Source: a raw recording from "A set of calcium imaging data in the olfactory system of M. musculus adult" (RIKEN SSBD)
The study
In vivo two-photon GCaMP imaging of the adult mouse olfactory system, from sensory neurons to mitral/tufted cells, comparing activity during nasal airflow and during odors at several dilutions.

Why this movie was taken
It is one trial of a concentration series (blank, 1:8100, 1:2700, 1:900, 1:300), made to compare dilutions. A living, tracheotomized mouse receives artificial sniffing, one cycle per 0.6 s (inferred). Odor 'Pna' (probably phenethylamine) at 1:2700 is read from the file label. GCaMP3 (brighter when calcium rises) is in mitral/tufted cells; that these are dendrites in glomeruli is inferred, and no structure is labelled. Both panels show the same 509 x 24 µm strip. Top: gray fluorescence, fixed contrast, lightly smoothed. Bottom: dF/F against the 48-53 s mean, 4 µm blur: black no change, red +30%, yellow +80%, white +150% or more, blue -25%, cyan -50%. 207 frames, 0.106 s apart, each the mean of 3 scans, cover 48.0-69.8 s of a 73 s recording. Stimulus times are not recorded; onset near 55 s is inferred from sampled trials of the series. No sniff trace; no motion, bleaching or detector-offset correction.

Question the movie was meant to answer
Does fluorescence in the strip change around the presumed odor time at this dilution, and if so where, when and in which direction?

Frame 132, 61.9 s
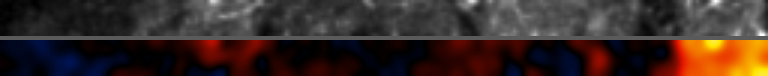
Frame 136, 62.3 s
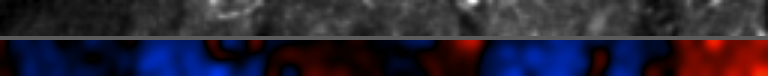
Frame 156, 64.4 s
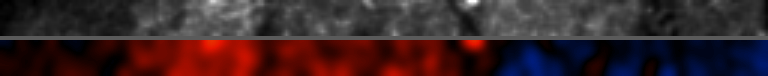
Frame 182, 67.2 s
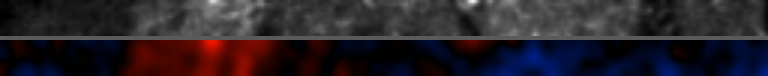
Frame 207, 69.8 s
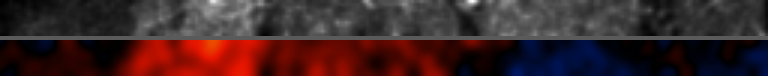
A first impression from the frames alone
Second, sustained excitation after odor, weaker at stronger doses. Seen: after its odor response and brief undershoot, this tuft climbs sniff by sniff from about 63.2 s and holds near +20% averaged over sniffs until the movie ends. The raised area stops at the patch border, and the end glomerulus, the strongest odor responder, is slightly below baseline. Earlier notes: the late rise is about +30% at 1:8100, +20% here, +12% at 1:900 and nearly absent at 1:300 and in the blank. Residual odor predicts the opposite order. Inference: odor may leave a dose-dependent after-state in which a released or more excitable tuft is driven again by plain airflow, while strong doses add inhibition that blocks it. Each dose has one trial, so trial order or a slow state change could mimic the ordering.

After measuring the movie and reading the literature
After odor ends, one glomerulus brightens again
In one mouse, after an odor ended, one smell-processing unit (of the three that the odor excited) brightened a second time for at least four seconds, clearly in two of four single trials; the rise was larger after weaker doses, but the trials were probably recorded in dose order, so dose and recording order cannot be told apart.

What cannot be settled comes first: there is one trial per dose in one mouse, no trial order, no odor or sniff trace, and no sensory-axon imaging. Dose and file order are identical, so the claimed dose effect is untested.

The second rise itself is real. In the main movie, glomerulus A responds to odor, dips to -0.08 at 62.7 s, climbs over about three seconds and stays near +0.20 to the end; the pre-odor variation is 0.007. It fills the patch, image structure does not move, and the gray panel agrees. It is clear in 2 of 4 odor movies (+0.20 at 1:2700, +0.29 at 1:8100), doubtful at 1:900 (+0.12), absent at 1:300 (+0.01) and in the one blank (-0.04). The largest six-sniff excursion anywhere in the blank is 0.098, and briefer drift in A reaches about 0.11. Only 1 of 3 odor-excited glomeruli does this.

The sniff rhythm helps with one rival. Odor moves the beat of A from about -38 degrees relative to glomerulus B to between -13 and 0; late, it is back at -38 to -49. If the late signal were a share of the odor response, the beat should be about 0.055 at -21 degrees in the two clear movies; it is about 0.099 at -39. With the climbing time course and the slightly suppressed end glomerulus, this argues against lingering odor, though a very weak trace is not excluded.

The rhythm does not support the proposed excitable state. A's beat grows, but after correction for brightness by only 22-27%, exactly as in B, which barely rises. The phase also returns at 1:300 without any rise. So airflow continues to modulate A, but nothing shows that it causes the raised mean. A valve-linked airflow change may contribute, because B rises and its beat grows in all five movies. E in the blank makes a lasting step of 0.075, a warning that slow shifts occur without odor.

The ordering is right in 4 of 4 odor movies, but baseline brightness and image similarity in A follow the file numbers, as expected if trials were recorded from strong to weak. Slow state change would give the same ranking. Inhibition growing with dose, known for the odor response of such glomeruli (PMC11908152), would too.

Post-odor activity in mouse M/T glomeruli is published (PMC13066794; an afterimage in Patterson 2013, not openable). What remains new is an ON glomerulus excited again afterward, and a possible inverse dose relation, which that paper calls untested. The source paper could not be read. Randomized repeats, longer recordings and stopping airflow after odor would decide.

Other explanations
1. Trial order or slow state change sets the size (about 50% for the ordering; the rest is chance). For: files 8, 9, 10, 11 run from strong to weak; baseline of A falls 0.219, 0.210, 0.197, 0.186 (if display contrast is shared), and A's image matches best between neighbouring numbers. Against: alone it does not explain the time-locked dip and climb.
For the cause of the rise itself:
2. Spontaneous fluctuation (about 15%). For: blank drifts up to 0.1, and E in the blank makes a lasting step of 0.075. Against: +0.20 and +0.29 with similar timing in two movies.
3. Valve or airflow step at odor end (about 13%). For: B rises by 0.05-0.10 after odor end in all odor movies and 0.05 near 63 s in the blank, and B's beat grows by 12-25% after brightness correction in all 5 movies. Against: A differs greatly between doses and falls back in the blank.
4. Lingering odor (about 10%). If the late signal were a share of the odor response, its beat should be 0.057 at -20 degrees (1:2700) and 0.053 at -22 (1:8100); observed 0.098 at -40 and 0.099 at -38. The signal climbs, and E is below baseline. Not excluded: a trace too weak to shift phase, since weaker doses shift it less.
5. Motion, focus, bleaching, averaging or display (about 2%). See checks.

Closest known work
Nearest opened: PMC13066794 (passages). Same: mouse M/T dendrite glomeruli show odor-specific OFF activity that outlasts odor. Differs: ON and OFF sets there are nearly exclusive and anticorrelated; here 1 glomerulus is excited in both. It says that scaling across concentration remains to be tested. What is left as new: a second excitation in an ON glomerulus, and a possible inverse relation to dose, the latter confounded.
Patterson, Lagier and Carleton 2013 (PMC3761593, not openable): title reports an odor afterimage; contents not checked.
PMC3578271 (opened): transient OFF responses in 3% of juxtaglomerular cells and 2% of responding glomerular regions.
PMC6397952 (opened): M/T cells that respond to concentration decrements, scaling up with step size; opposite direction to here, and single-sniff scale.
PMC11908152 (opened): M/T glomeruli whose odor response falls with dose through interglomerular inhibition; fits the odor response of A; passages read do not cover post-odor activity.
PMC3610170 (opened): sniff bursts at odor offset can mimic offset responses; here sniffing is artificial.
PMC8059884 (opened): glutamate input can decay slowly after odor; no dip then climb described in the passages read.

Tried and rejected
Motion or focus change: rejected by registration and pattern correlation. Colour-map or offset artefact: rejected, gray panel agrees with and without dark subtraction. Averaging and excerpting: 3-scan averaging and a 4 µm blur cannot make a seconds-long rise across an 80 µm patch; the 48-53 s baseline is flat in A, but activity before 48 s is not shown, so a return to an earlier higher level cannot be excluded, and the end after 69.8 s is cut. 
Raised gain special to A: came out against. Phase as proof that airflow causes the raised mean: withdrawn, since phase returns at 1:300 without a rise. Residual odor sharing the odor beat: came out against. Trial order: cannot be rejected. The first reader's 1:900 value: not safely above drift. Checks stopped with script errors and were rerun as a check, whose printed output was cut before the last movie; checks cover it.

